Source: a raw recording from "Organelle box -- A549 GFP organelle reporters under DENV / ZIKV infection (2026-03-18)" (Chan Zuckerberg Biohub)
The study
Live human A549 lung adenocarcinoma cells, each well carrying one of six GFP-tagged organelle markers, were imaged in 3D on a spinning-disk confocal in two uninfected wells, a dengue-virus well and a Zika-virus well. The collection pairs organelle reporters with label-free phase under each condition.

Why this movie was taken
It is one of 9 fields from the Zika well D4 with this marker; dengue (C4) and uninfected (A4, B4) fields were filmed the same way. It was not chosen for what it shows and may be uneventful. Left: GFP-tagged ATG101, a marker for autophagosome formation sites, as a maximum projection that may not span the full cell depth (gamma 0.7, fixed contrast, brightest parts can saturate). Right: one plane of phase reconstructed from brightfield. No channel reports which cells are infected. Four frames, at 0, 6, 12 and 18 h after the first; filming began a few hours after virus was added, exact time and dose not given. Cells can move, divide or detach unseen between frames. 0.353 µm per pixel. Bleaching, drift and focus are uncorrected. Fields of one well may overlap and are not independent replicates.

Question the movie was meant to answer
Do the ATG101 signal and the cells' shape, number or arrangement change over 18 h in a Zika-virus-exposed well, and if so how, compared with the uninfected and dengue wells?

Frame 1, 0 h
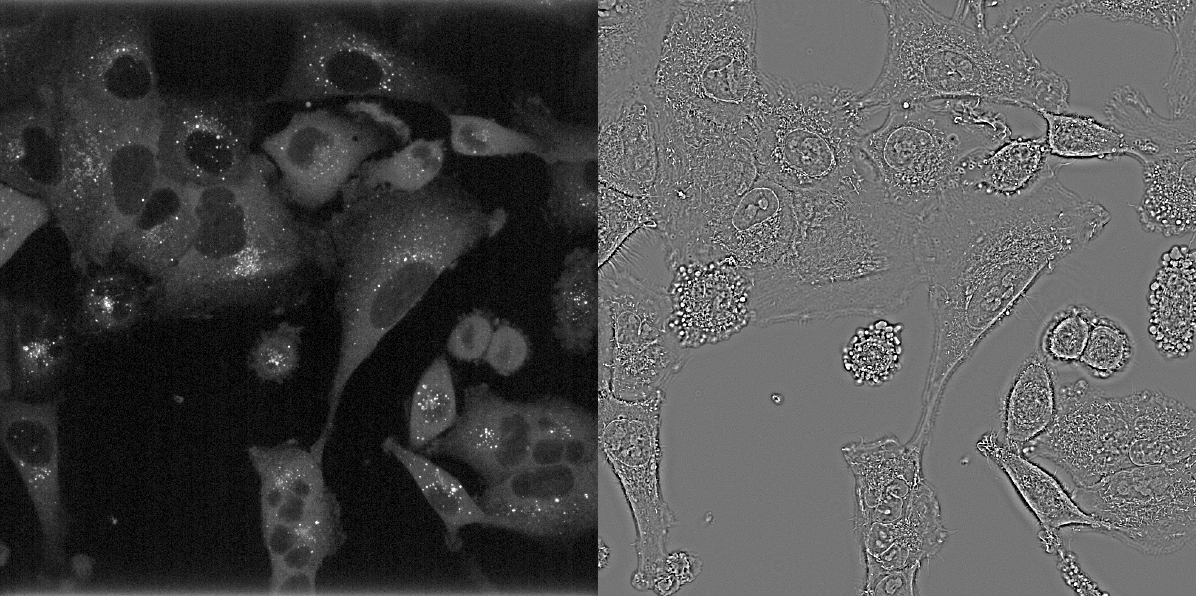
A549 cells regulate autophagy partly through the ULK1 complex, in which ATG101 partners with and stabilises ATG13. In other work, ATG101 is largely cytosolic in fed cells, and starvation or mTOR inhibition gathers the complex at ER-associated sites where phagophores begin. Zika virus remodels ER membrane into replication compartments, and in other cell types its NS4A and NS4B proteins dampen Akt-mTOR signalling and induce autophagy. The experiment therefore asks whether exposure changes ATG101 recruitment, and whether the cells round up or die.

A few hours into exposure, most cells are spread and attached in a patchy, subconfluent layer. ATG101 forms a diffuse cytoplasmic pool that leaves most nuclei darker, plus puncta that are scattered in some cells and clustered beside the nucleus in others. The puncta are probably initiation sites, though a still frame cannot separate these from aggregates or autofluorescent lysosomes. Expression also varies between cells.

Two smooth, rounded cells pressed together, with few puncta, are probably daughters of a recent division. Several other rounded cells have knobbly, blebbed surfaces and dense central puncta, suggesting stress, death or poor attachment. Since this is so early and infection is unmarked, these cells cannot be attributed to virus; they are part of the baseline.

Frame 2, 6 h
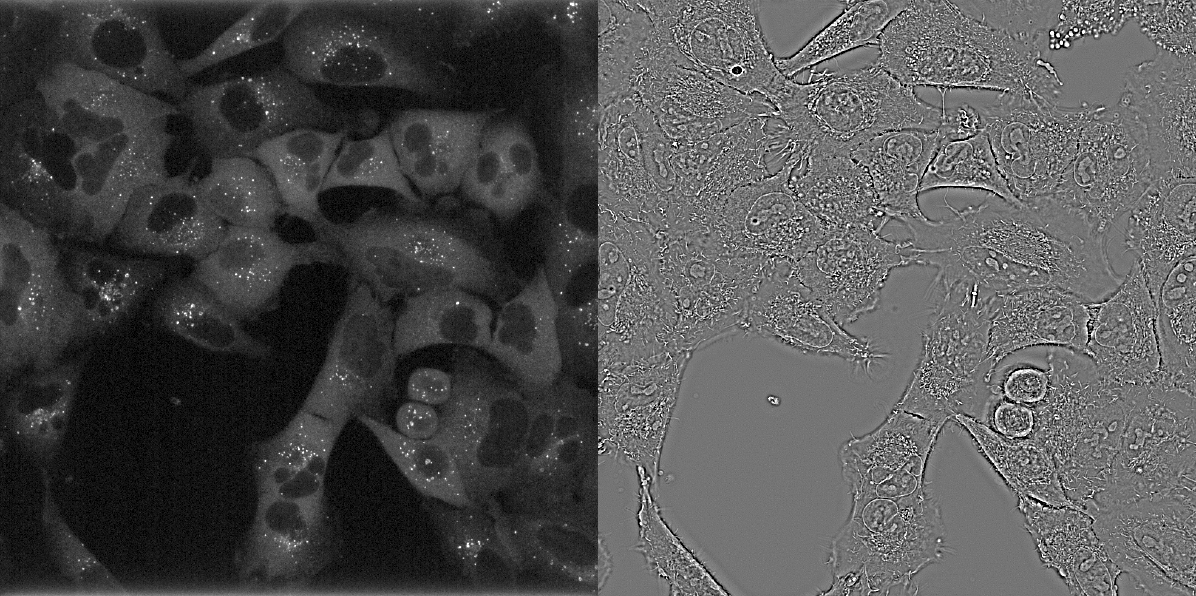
The cells are still spreading, dividing and closing ranks, with no sign of a virus-driven collapse. Flat, mutually contacting cells now fill much of the formerly open right side, so bare ground falls from about 29% to 17% of the field, although a large bare area remains. Where the smooth, rounded pair sat, two spread neighbours with sparse ATG101 puncta now lie close by, probably the same daughters after re-adhering. Just below them is a new rounded pair, probably from the puncta-rich spindle-shaped cell that stood there. That cell held about 25 bright puncta and the two rounded cells hold about 13 and 11, which fits a roughly even sharing at division, though the division itself fell between frames.

Most knobbly cells are gone from their earlier places, and flat cells, some with bright puncta clusters, now occupy or adjoin those sites. Respreading has become likelier than death, because knobbly cells in uninfected wells also give way to flat cells; detachment remains possible. One beaded cell margin persists at the top edge.

ATG101 remains a diffuse pool plus variable, often juxtanuclear puncta. Puncta per cell area do not rise, so there is no field-wide shift in recruitment.

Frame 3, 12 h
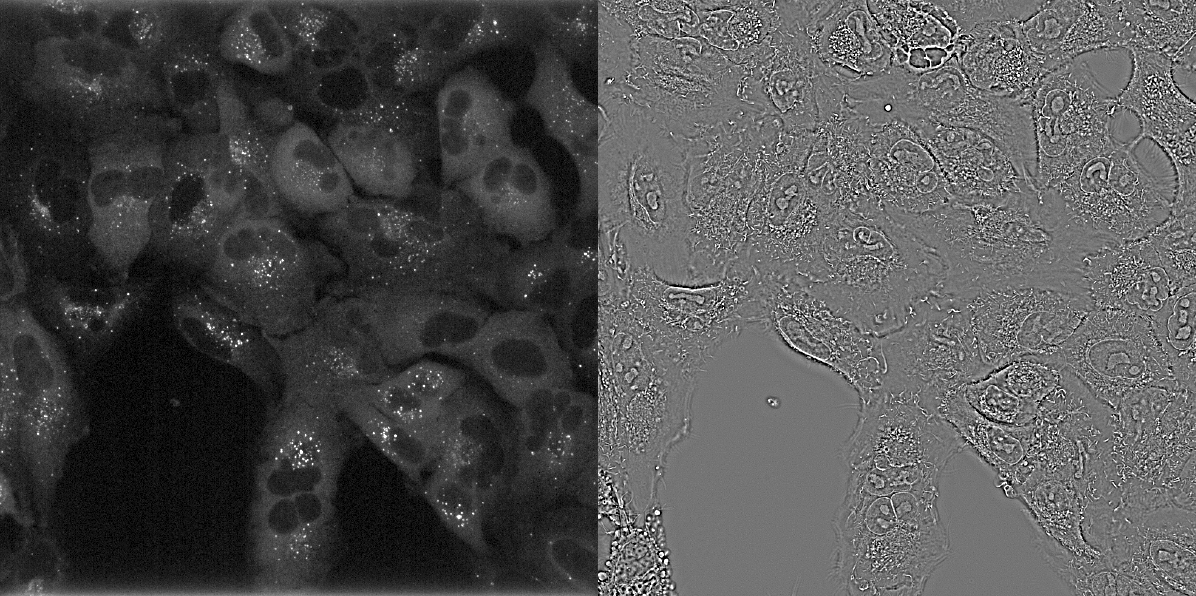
The cells keep closing the layer: the crescent-shaped gaps between central neighbours have sealed, the large bare area is narrower at its top, and the open ground at the upper right has shrunk to a few rounded gaps between cells. The puncta-rich rounded pair is gone, and two flat, puncta-rich cells sit at that site. They are probably the same daughters after respreading, which supports the earlier division reading. The sparse-puncta neighbours beside them remain sparse, so ATG101 puncta load looks like a persistent, perhaps inherited cell state rather than a uniform response to virus.

ATG101 clusters beside the nucleus look tighter or brighter in some cells, such as the one bordering the bare area, and bright puncta rise slightly, from about 17 to 20 per 1000 µm² of cells. More initiation could explain this, as could puncta gathering or a change in cell depth within the projection. The brightest diffuse pools are slightly dimmer, which happens in uninfected wells too and so probably reflects spreading or bleaching. In several upper-right cells, coarse granules in phase now crowd beside the nucleus, near the ATG101 puncta, suggesting that organelles are gathering there.

A coarsely granular cell at the lower left and a rough-edged one at the top may be stressed or dying; neither can be assigned to Zika.

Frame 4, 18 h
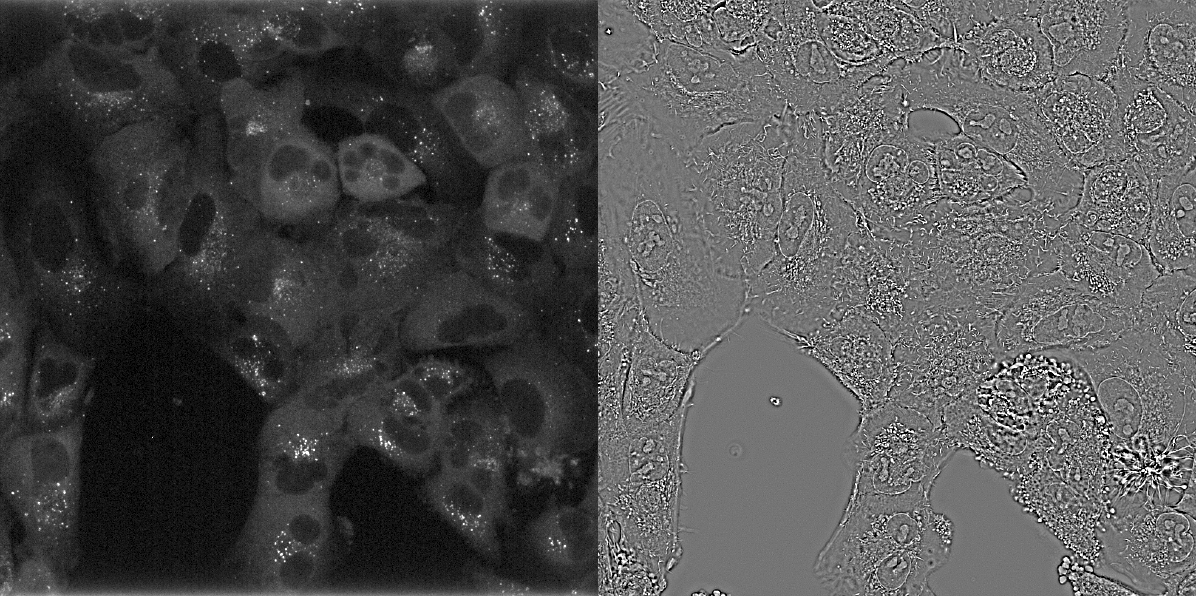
The layer has almost stopped closing while one cluster becomes sick-looking. The rounded gaps at the upper right have sealed, although a small oval one has opened among the upper central cells; bare ground barely falls. Cells bordering the large bare area now form a smoother, tauter edge, probably through edge contractility.

The puncta-rich cells beside the smaller bare area have become coarsely granular and blebbed in phase, next to a spiky mass with ragged ATG101 signal. A multilobed, puncta-bearing cell lay there 6 h ago and is no longer evident, so the mass is probably its debris. The puncta-rich pair keeps its puncta and dark nuclei, but its diffuse ATG101 falls by roughly a quarter while bright cells elsewhere hold theirs. Partial leakage, spreading or a depth change could explain that. Similar blebbed cells appear in a dengue-well field, so this is not a Zika signature.

In a few upper-right cells the coarse perinuclear granules now form compact, ring-bounded bodies, the clearest about 14 µm across, with ATG101 puncta and haze inside. In other human cells Zika builds a toroidal, ER-derived replication compartment beside the nucleus by 24 h (PMC13517270). These bodies could be that, or organelles crowded around the centrosome.

The lower-left corner still holds granular material; the rough-edged top cell cannot be identified with confidence. ATG101 clusters still vary by cell, with no field-wide recruitment.

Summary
ATG101 stabilises ATG13 within the ULK1 complex, which in other work gathers at ER-associated sites to start autophagosomes. Here the A549 cells hold ATG101 as a diffuse cytoplasmic pool plus puncta, probably including initiation sites, whose number and position vary between neighbours.

At 0 h the layer is patchy, with a smooth rounded pair and several knobbly rounded cells. By 6 h spread cells have filled much of the open space, cutting bare ground from about 29% to 17% of the field, and most knobbly cells are no longer at their earlier sites. A new puncta-rich pair has appeared, probably from a division between frames. By 12 h two flat, puncta-rich cells occupy that site, central gaps have closed and the upper-right opening has shrunk. By 18 h that opening has sealed, closure has nearly stalled at about 13% bare, and cells border the large bare area with a smooth, taut edge. A cluster including the puncta-rich site has become granular and blebbed beside probable cell debris, and a few upper-right cells carry compact granular bodies beside the nucleus. Spreading, movement and probable division therefore dominate, with local rather than widespread damage.

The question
Partly. Between 0 and 18 h the cells clearly become flatter and more confluent; a rough count gives about 25 cells at 0 h and 35 at 6 h, through probable division, migration or both. Two uninfected and two dengue fields also close, from 32–41% bare to 8–13%, so closure is not a Zika effect. ATG101 puncta density shows no rise (about 39 to 35 per 1000 µm² of cells here; 36 to 22 and 40 to 35 uninfected; 31 to 31 and 34 to 27 dengue). The brightest diffuse pools dim in most fields, including uninfected ones. These few fields therefore show no Zika-specific recruitment, though subtle or single-cell effects could be missed. Knobbly cells occur at 0 h in every condition, and a blebbed, granular cell state at 18 h also appears in dengue. In other A549 work at one infectious unit per cell, Zika rounding becomes measurable near 24 h after infection (PMC9431523), so filming may have ended before or near overt damage. With no infection marker, no change can be assigned to Zika.

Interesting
1. Puncta load may pass through division. A cell with about 25 bright puncta is replaced by probable daughters with about 13 and 11 at 6 h, both still puncta-rich at 12 h, while a sparse pair stays sparse. This could reflect inherited autophagy state, reporter level or stable aggregates. Confidence is moderate to low. Test by filming every few minutes with lineage tracking, WIPI2 or LC3 co-labelling and a ULK1 inhibitor.

2. A few upper-right cells gather coarse granules beside the nucleus at 12 h and show ring-bounded bodies, the clearest about 14 µm across, with ATG101 inside at 18 h. The two uninfected fields show looser perinuclear granules. Zika replication compartments are one candidate (PMC13517270); crowding of organelles around the centrosome, focus or chance are others. Confidence is low. Test with viral envelope or NS3 staining, an ER marker and blind scoring in all wells. Separately, the multilobed or multiple nuclei here also occur in uninfected and dengue fields, so they look like a feature of this cell line; some smaller compartments may be vacuoles.

3. Blebbing may often be reversible. Flat cells occupy or adjoin knobbly-cell sites from 0 h, and knobbly cells in an uninfected well likewise give way to flat cells. The 18 h cluster could differ, since its puncta-rich pair has lost about a quarter of its diffuse ATG101. Confidence is low to moderate. Test with faster imaging, a membrane-integrity dye, a caspase reporter and viral antigen staining.

